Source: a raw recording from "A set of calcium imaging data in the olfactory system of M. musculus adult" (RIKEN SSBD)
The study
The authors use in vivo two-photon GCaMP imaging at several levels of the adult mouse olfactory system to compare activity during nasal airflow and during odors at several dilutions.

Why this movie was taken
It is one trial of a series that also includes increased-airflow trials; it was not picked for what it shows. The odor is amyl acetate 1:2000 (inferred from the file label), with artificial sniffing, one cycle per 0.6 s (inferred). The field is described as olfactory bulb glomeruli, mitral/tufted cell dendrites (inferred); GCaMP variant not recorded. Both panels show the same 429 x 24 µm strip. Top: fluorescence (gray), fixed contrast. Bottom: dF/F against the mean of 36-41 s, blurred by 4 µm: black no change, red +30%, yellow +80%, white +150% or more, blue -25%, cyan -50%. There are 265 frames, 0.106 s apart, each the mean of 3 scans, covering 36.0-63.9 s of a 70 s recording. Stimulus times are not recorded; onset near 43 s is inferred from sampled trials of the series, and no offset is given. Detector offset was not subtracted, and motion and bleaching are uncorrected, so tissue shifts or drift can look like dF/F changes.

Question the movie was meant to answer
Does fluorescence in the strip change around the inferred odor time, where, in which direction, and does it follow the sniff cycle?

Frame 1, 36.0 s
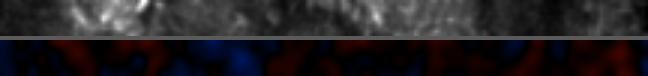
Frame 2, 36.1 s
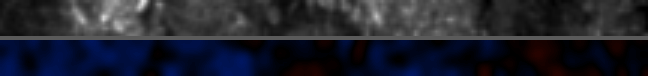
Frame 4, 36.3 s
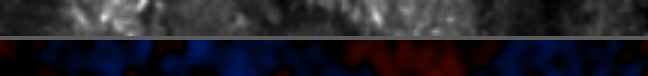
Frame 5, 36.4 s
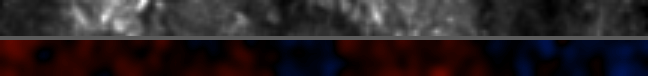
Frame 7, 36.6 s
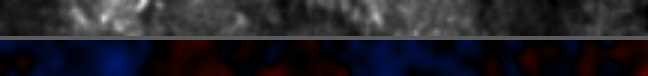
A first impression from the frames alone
The unit that follows airflow most strongly at rest is the same unit that odor suppresses, with the same border. Seen: before odor the largest sniff-period swings (about 7-8% either side) stop at the same border, about 110 µm along, where the sustained dip stops during odor (compare 39.2 s with 44.0 s). The dim outer tissue joins both. Inference: the two phenomena share one anatomical unit, so suppression may be the removal of airflow-driven tonic input rather than added inhibition. The notes report a rise of this territory in the airflow trial, which fits a mechanosensitive glomerulus that this odor silences.

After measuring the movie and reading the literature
Sniff-pulsing bulb unit is dimmed by odor
In one strip of mouse olfactory bulb, in a single odor trial, the one patch that pulses most with each artificial sniff at rest is also the patch that amyl acetate dims most, within the same edge, but about half of its pulse persists during odor and its neighbors respond more strongly when airflow is raised.

This is one territory in one odor trial. Its cause is untested: no stopped-airflow trial, sensory-axon movie, second odor or second field was available.

In an artificially sniffed mouse the left territory of the strip (A, 0 to about 106 um) brightens and dims once per 0.6 s sniff more than anything else in the field: 7-8% either side in the core and 6% in the dim outer tissue, against 3-4% in neighbors B and D. The separate airflow trial reproduces the map (r = 0.98). Amyl acetate lowers A by about 23% in the core and 17% in the outer tissue while D rises. In 18 of 18 odor cycles A's mean and swing are below every pre-odor cycle; in the airflow trial 0 of 18 are. Ripple and dip end at the same place, 102-107 and 106.6 um, within the blur. Movement predicts under 1% change, the dip recovers, scan averaging costs 5% of the ripple, and brightness regressed out leaves the pixel match at -0.88. The observation is confirmed.

The interpretation holds in part. A shared border says both signals come from one unit, most simply one glomerulus with its surround. It does not say how odor lowers it. A is not silenced: about half of its ripple survives with its timing preserved. Nor is A the best airflow detector. When airflow rises, A gains 15% while B peaks at 65% and D gains 30%; A's ripple grows 11% early on, D's 87%.

Ripple and mean move together in 8 of 8 territory-trial pairs. D, excited by the odor, falls 16% below rest afterwards and loses most of its ripple. The joint fall in A is therefore a general consequence of changing drive or gain, possibly sharpened by the indicator, and cannot separate lost sensory input from added inhibition. B goes against simple proportionality, losing 65% of its ripple with a 6% dip. A's dip appears one frame after D's rise, but A lags D by about 80 ms at rest too. I favor inhibition from activated glomeruli (about 50%) over peripheral inhibition (about 25%); this is inference.

No rule across units follows: D ripples as much as B yet is excited, and the full-strip correlation is only about -0.5.

The probable source paper (Iwata 2017) could not be read. The nearest opened paper describes an airflow-dependent basal map permitting graded decreases; others describe airflow-locked output, suppression visible only against ongoing activity and suppressed glomeruli beside excited ones. What remains new is one clean overlap of the two maps.

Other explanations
1. COMPLETE REMOVAL OF AIRFLOW-DRIVEN INPUT (A 'silenced'). Against: about 48% of the core ripple persists; 0.034 for all of A against at most 0.008 at control frequencies. Under 5%. Partial removal remains open.

2. A IS THE MOST AIRFLOW-SENSITIVE UNIT. For: largest resting ripple. Against: with increased airflow A rises +0.15, against +0.37 at 110-160 um (B peak 0.65), D +0.30 and E +0.26; early in the step A's ripple grows 0.073 to 0.081 (11%) while D's grows 0.041 to 0.077 (87%). A ceiling in A is possible. About 10%.

3. ADDED INHIBITION BY THE BULB CIRCUIT. For: strongly excited neighbor D; A leaves its template at 43.50 s, one frame after D and E. Against: A already lags D by about 50 deg (about 80 ms) at rest, so the delay does not discriminate. Untested; about 50%.

4. PERIPHERAL INHIBITION OF A's SENSORY NEURONS. For: ripple falls at least as much as mean. Against: not specific. Untested; about 25%.

5. INDICATOR NONLINEARITY exaggerates the ripple loss. Plausible contributor; it poorly explains B. As sole cause of the ripple loss 10-15%.

6. MOTION, BLEACHING, PROJECTION OR AVERAGING. Not the main cause. The strip is a single plane; averaging 3 scans removes 5% of the ripple and cannot create a sustained dip. The 4 um blur limits how finely borders can be compared. Out-of-focus light may explain the dim outer tissue following the core.

7. SHARED BRIGHTNESS/OFFSET SCALING. Contributes little to the pixel match: -0.88 in A with brightness regressed out.

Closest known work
NEAREST OPENED: PMC13116878 (2026; passages). A glomerulus-specific basal activity map, reduced by nostril plugging, said to permit graded decreases to odor. Same: airflow-dependent resting activity as substrate for odor decreases. Differs: no per-sniff ripple or shared border in the passages read. Left as new: one example in which the sniff-ripple and odor-dip maps coincide.

- PMC6597857 (2019; opened in passages). Artificial inhalation, two-photon GCaMP6f; states that about a third of mitral/tufted cells show odor suppression of ongoing activity (citing earlier work) and that detecting inhalation-linked suppression depended on baseline activity. Differs: cells, 0.25 Hz, no shared border.
- PMC11908152 (2025 preprint; opened in passages). Mitral/tufted glomeruli in awake mice; suppression grows with excitation in the same field (r = -0.67), attributed to interglomerular inhibition. Differs: passages read do not treat resting sniff coupling.
- PMC3027679 (2011; opened in passages). Rats with airflow uncoupled from breathing; deodorized airflow makes mitral/tufted cells fire in step with the cycle. Differs: single units, no map.
- PMC7335155 (2020; opened in passages). Inhibitory responses more easily detected in sensory-axon glomeruli than in cell bodies; a peripheral route is possible in principle.
- PMC12506969 (2025; opened in passages). Cites glomerulus-specific sniff mechanosensation; images inhibitory neurons.
- PMC6596515 (Wu 2017): attempted, not open.

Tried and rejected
Motion as source: displacement estimate with a 1 um positive control recovered as 1.1 um; measured shifts predict under 1% mean dF/F. Brightness as source of the pixel match: regressed out, match stays. Control frequencies for ripple. Onset order as test of inhibition: uninformative, because A lags D similarly at rest. General relation across territories: not found. Extrapolating the ripple-mean line to zero ripple (A -0.37 odor, -0.66 airflow) was inconsistent and not used. My earlier wording that A's ripple hardly changes with airflow is narrowed: it rises 11% early. First motion script failed.

